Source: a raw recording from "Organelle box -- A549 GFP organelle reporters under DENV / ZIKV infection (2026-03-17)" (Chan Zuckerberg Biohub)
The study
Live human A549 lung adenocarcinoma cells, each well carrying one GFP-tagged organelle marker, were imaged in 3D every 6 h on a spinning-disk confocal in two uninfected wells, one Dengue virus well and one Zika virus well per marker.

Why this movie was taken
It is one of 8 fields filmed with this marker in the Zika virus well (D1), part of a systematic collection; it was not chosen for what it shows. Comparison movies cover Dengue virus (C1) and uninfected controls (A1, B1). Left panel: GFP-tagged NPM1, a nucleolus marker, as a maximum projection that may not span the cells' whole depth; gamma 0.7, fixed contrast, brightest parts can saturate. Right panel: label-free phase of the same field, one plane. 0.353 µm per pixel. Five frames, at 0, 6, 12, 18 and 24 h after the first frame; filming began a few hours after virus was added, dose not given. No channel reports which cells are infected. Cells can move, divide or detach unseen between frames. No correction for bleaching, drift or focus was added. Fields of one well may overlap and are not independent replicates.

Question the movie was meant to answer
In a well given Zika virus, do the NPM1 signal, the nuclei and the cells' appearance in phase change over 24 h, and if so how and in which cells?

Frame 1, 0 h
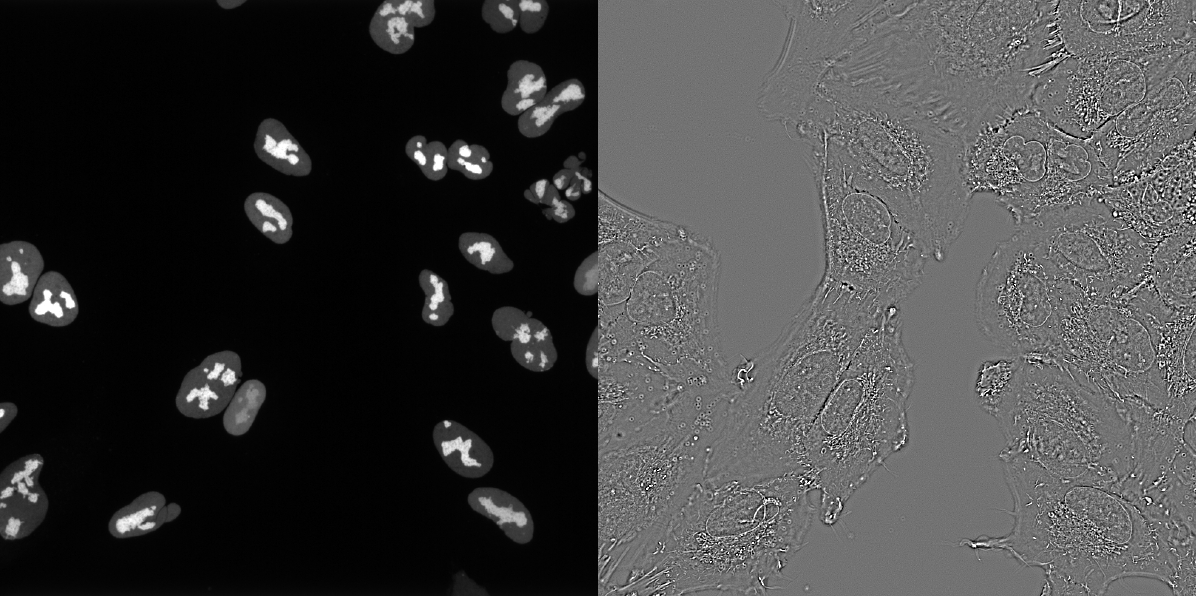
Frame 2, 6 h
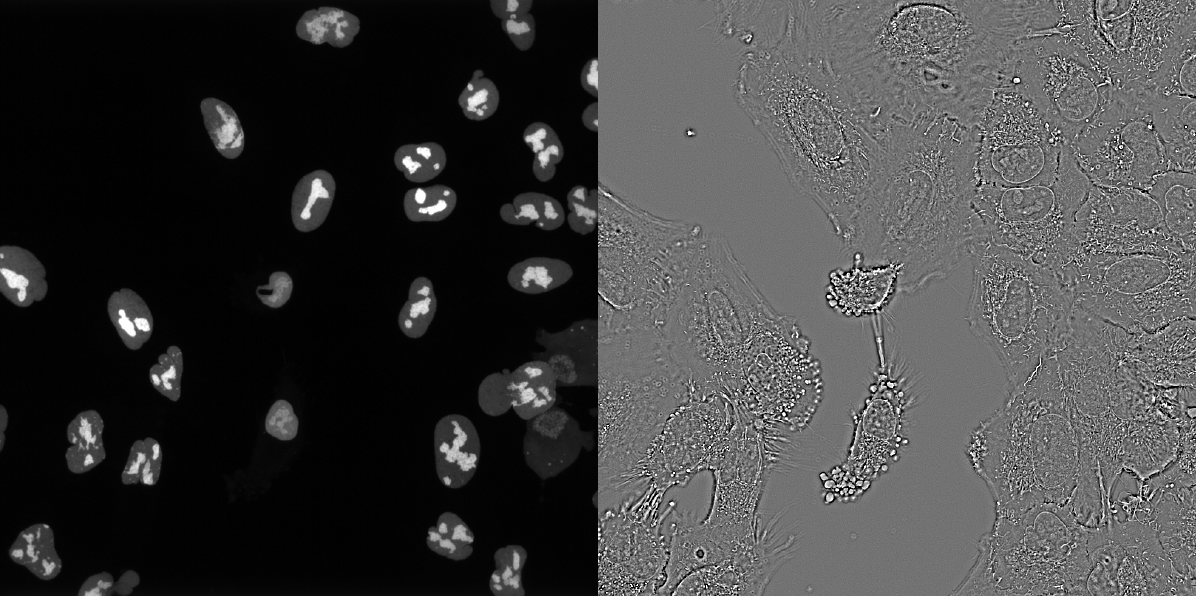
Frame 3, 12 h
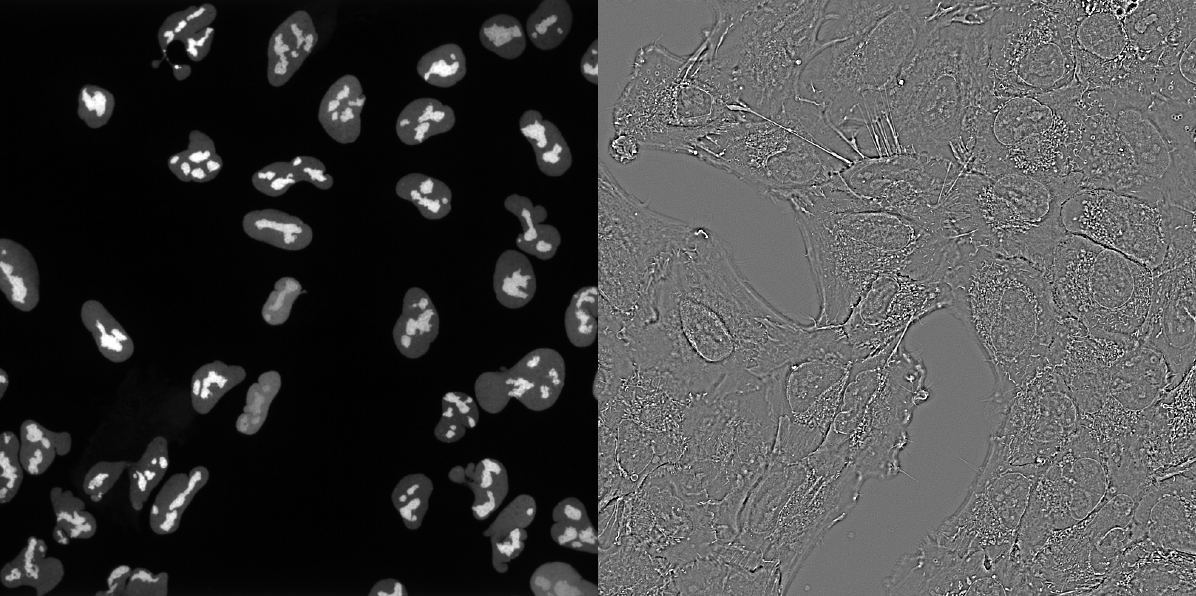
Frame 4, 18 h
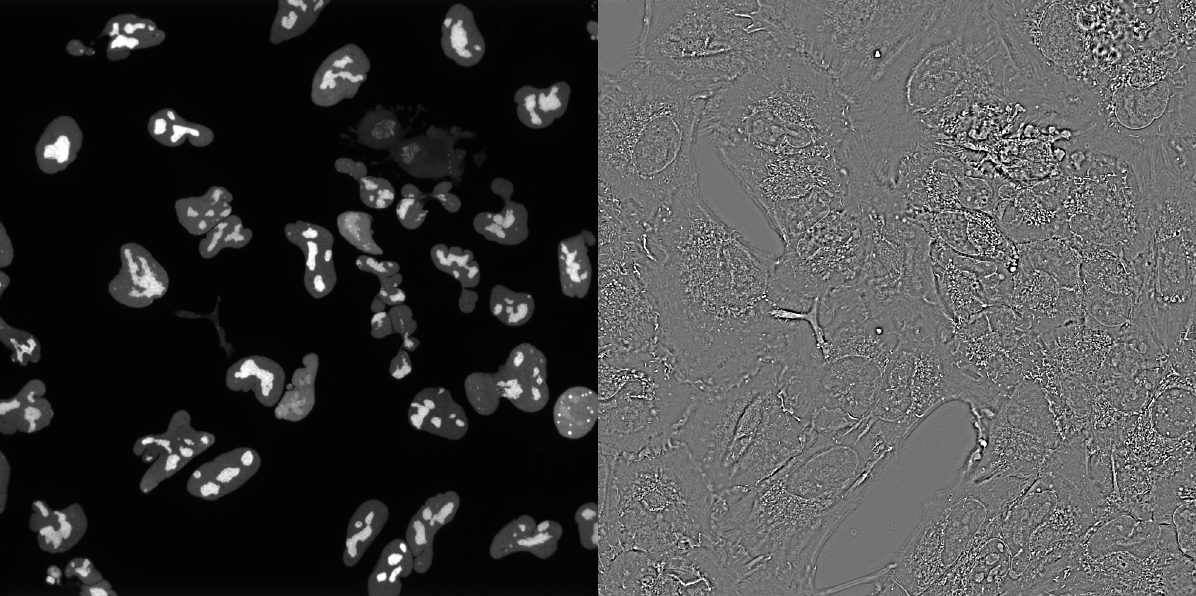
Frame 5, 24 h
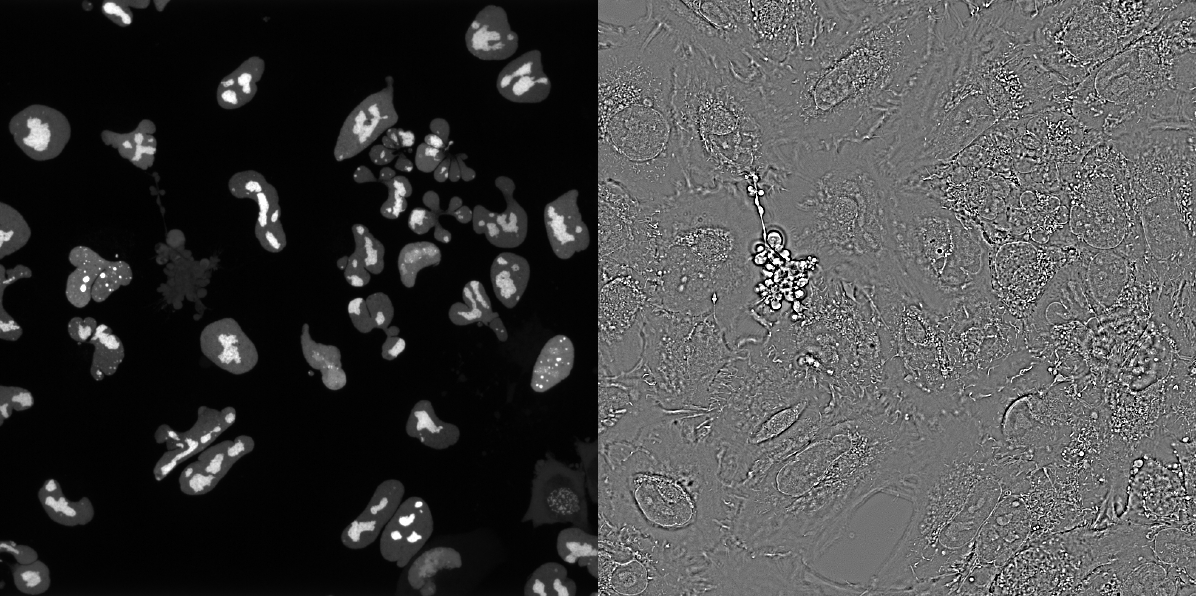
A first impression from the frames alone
Two neighbouring mitotic-looking cells are followed by two matching petal-like, multi-piece nuclei. Seen: at 18 h two adjacent bodies hold grainy, strand-like NPM1 in labelled cytoplasm. At 24 h two adjacent clusters of many small teardrop nuclear pieces occupy the site, in spread cells, several with NPM1 bodies. Known: NPM1 coats mitotic chromosomes, and chromosomes that fail to gather into one mass can rebuild separate envelopes. Inference: if these are sisters, the similar defect on both sides points to a shared problem in the mitosis or in envelope reassembly, rather than independent later damage. The rebuilding of NPM1 bodies in small pieces would show that nucleoli can reform in partial genomes. Continuity across the 6 h gap is not proven.

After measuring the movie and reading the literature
Dividing pair probably leaves two petal-shaped nuclei
In one of six dividing pairs looked at in three Zika-well fields, two cells that look like sisters were replaced six hours later, at about the same spot, by two cells with petal-like lobed nuclei; whether the virus, or the division itself, caused this is untested.

What could not be tested comes first: no DNA, envelope, tubulin or infection label exists, frames are 6 h apart, and the one repeat test available went against a general claim. Of six dividing pairs viewed in three ZIKV fields, one gave two petal-like nuclei; 0 of 3 uninfected pairs and 0 of 1 DENV pair did, and several outcomes were untraceable. These numbers cannot separate virus from control.

The index event is real in the pixels. At 18 h two touching, blebbing cells have NPM1 through the cytoplasm and one main grainy mass each. Similar pairs occur in uninfected wells, and NPM1 release in mitosis is established knowledge, so late mitosis or telophase is the likely stage. At 24 h two clusters of teardrop lobes lie there, with strong NPM1 bodies in all four left pieces and two of six right pieces.

Same cells? Three neighbours keep recognisable shapes, and the clusters lie 8-10 µm from the masses, but nearby nuclei move unevenly. Likely, not proven. "Matching" is loose: the right cluster has nearly twice the left's area and signal.

Where do lobes arise? One main mass per cell makes scattered chromosomes less likely. But the right cell has a row of small dots, a second piece per window was not identified, and NPM1 is not DNA. Lobes converge on a hub, and several may be joined. The projection can hide necks and merge heights, so "polylobed" is safer than "multi-piece"; several outlines are seen in phase too. Lobulation from misplaced microtubules at telophase is known, and ZIKV vesicles gather at the microtubule-organising centre in A549. Interphase shaping remains a rival.

Is virus involved? At 24 h nuclei with solidity below 0.85 number 10/28, 16/32 and 11/31 in ZIKV fields, 5/25 and 0/25 uninfected, 3/16 DENV; small pieces 17, 14, 7 against none. Against this: it is one denser ZIKV well; at a cut of 0.9 the DENV field (0.56) matches ZIKV (0.45-0.59); controls differ from each other; ZIKV_1 does not rise steadily after 12 h.

Nearest print is live imaging of abnormal mitoses and micronuclei in ZIKV-infected neural progenitors; another study saw normal mitoses in infected SNB19. What is left as new is one pair of hub-centred petal nuclei with nucleoli in several lobes. Mitotic origin is about even odds; a viral reassembly defect, for instance through ANKLE2, is a hypothesis. Filming DNA, lamin, tubulin and a viral marker every few minutes would decide.

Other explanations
1. Interphase lobing by a hub (replication compartment, aggresome or MTOC), with mitosis incidental or permissive: about 28%. FOR: a ZIKV_1 cell near (50,305) at 24 h has lobes round a dark hub and granular phase texture; automatic matches go smooth to lobed in 1/10, 5/9, 3/13 in ZIKV fields, 0/14 and 0/11 in controls, 1/5 in DENV; ZIKV vesicles gather at the MTOC in A549. AGAINST: several matches look wrong on viewing; lobed to smooth also occurs (1/3, 0/4, 2/11 ZIKV; 1/1 in one control); our pair was in division at 18 h.
2. Chromosome scattering, laggards or multipolar mitosis giving micronuclei: about 12%. FOR: reported in ZIKV-infected cells; dots in the right cell; DNA unlabelled. AGAINST: one main NPM1 mass per cell; several lobes seem joined at the hub.
3. Other cells moved in, or the 18 h cells died: about 7%. AGAINST: local bookkeeping mostly closes; texture at the site in phase fits spread cells.
4. Ordinary lobulation of this line, stronger with crowding: about 3% for the pair, a serious rival for the field excess. FOR: a multi-piece nucleus at 0 h in the main movie; lobed nuclei in controls.
5. Projection artefact creating the whole pattern: unlikely. A maximum projection can overlay lobes from different heights, hide necks or miss planes, so piece number, area and separateness are uncertain; a brightness threshold can cut dim necks. It would not easily make dark gaps between lobes, and several lobe outlines are visible in the independent phase plane. Averaging and excerpting do not apply; the 6 h sampling is what leaves identity open.

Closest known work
Nearest: PMC5180086 (passages opened): live H2B imaging of ZIKV-infected human NPC; abnormal mitoses, laggards, multipolarity, micronuclei, death. Same: defective division outcomes in ZIKV cultures. Left as new: paired hub-centred petal nuclei with NPM1 bodies, in A549, one event; the passages read do not describe it.
PMC4350100 (passages opened): closest mechanism; YB-1 knockdown, lobulated G1 nuclei from misplaced microtubules at telophase, reduced by low nocodazole. No virus.
PMC5303270 (passages opened): extra centriolar foci and multipolar spindles with ZIKV, similar with DENV in HeLa.
PMC8699624 (passages opened): microtubules at the core of a toroidal ZIKV viroplasm; the few mitoses in infected SNB19 looked bipolar with normal cytokinesis, which speaks against gross spindle failure.
PMC13288479 (passages opened): ZIKV and WNV vesicles gather at the MTOC in A549; no lobed nuclei in passages read.
PMC11796389 (passages opened): ZIKV NS4A redistributes ANKLE2; binding shared by DENV and other flaviviruses. PMC11379398 (passages opened): Ankle2 loss raises post-mitotic fragmented nuclei in Drosophila cells. A candidate route only.
PMC13517270 (opened): nuclear shape terms gave no match.

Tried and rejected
Telophase mass compactness across movies: failed where a bright nucleus lay in the window, so not used as a group comparison. Automatic nearest-neighbour tracking: several smooth-to-lobed matches doubtful on viewing; kept as a hint. Pooled Fisher test on 24 h solidity (odds ratio 6.2, p about 1e-4): treats cells of one well as independent, so not relied on. Watershed under-split the left cluster. Pair outcomes were viewed by eye, not blind, and too few were traceable for a rate. Search limit reached, so literature on polylobed nuclei and microtubule asters is incompletely checked. My first filing gave the pair reading 60%, called the observation fully confirmed and said lobing rises with time in all ZIKV fields; all three were too strong.

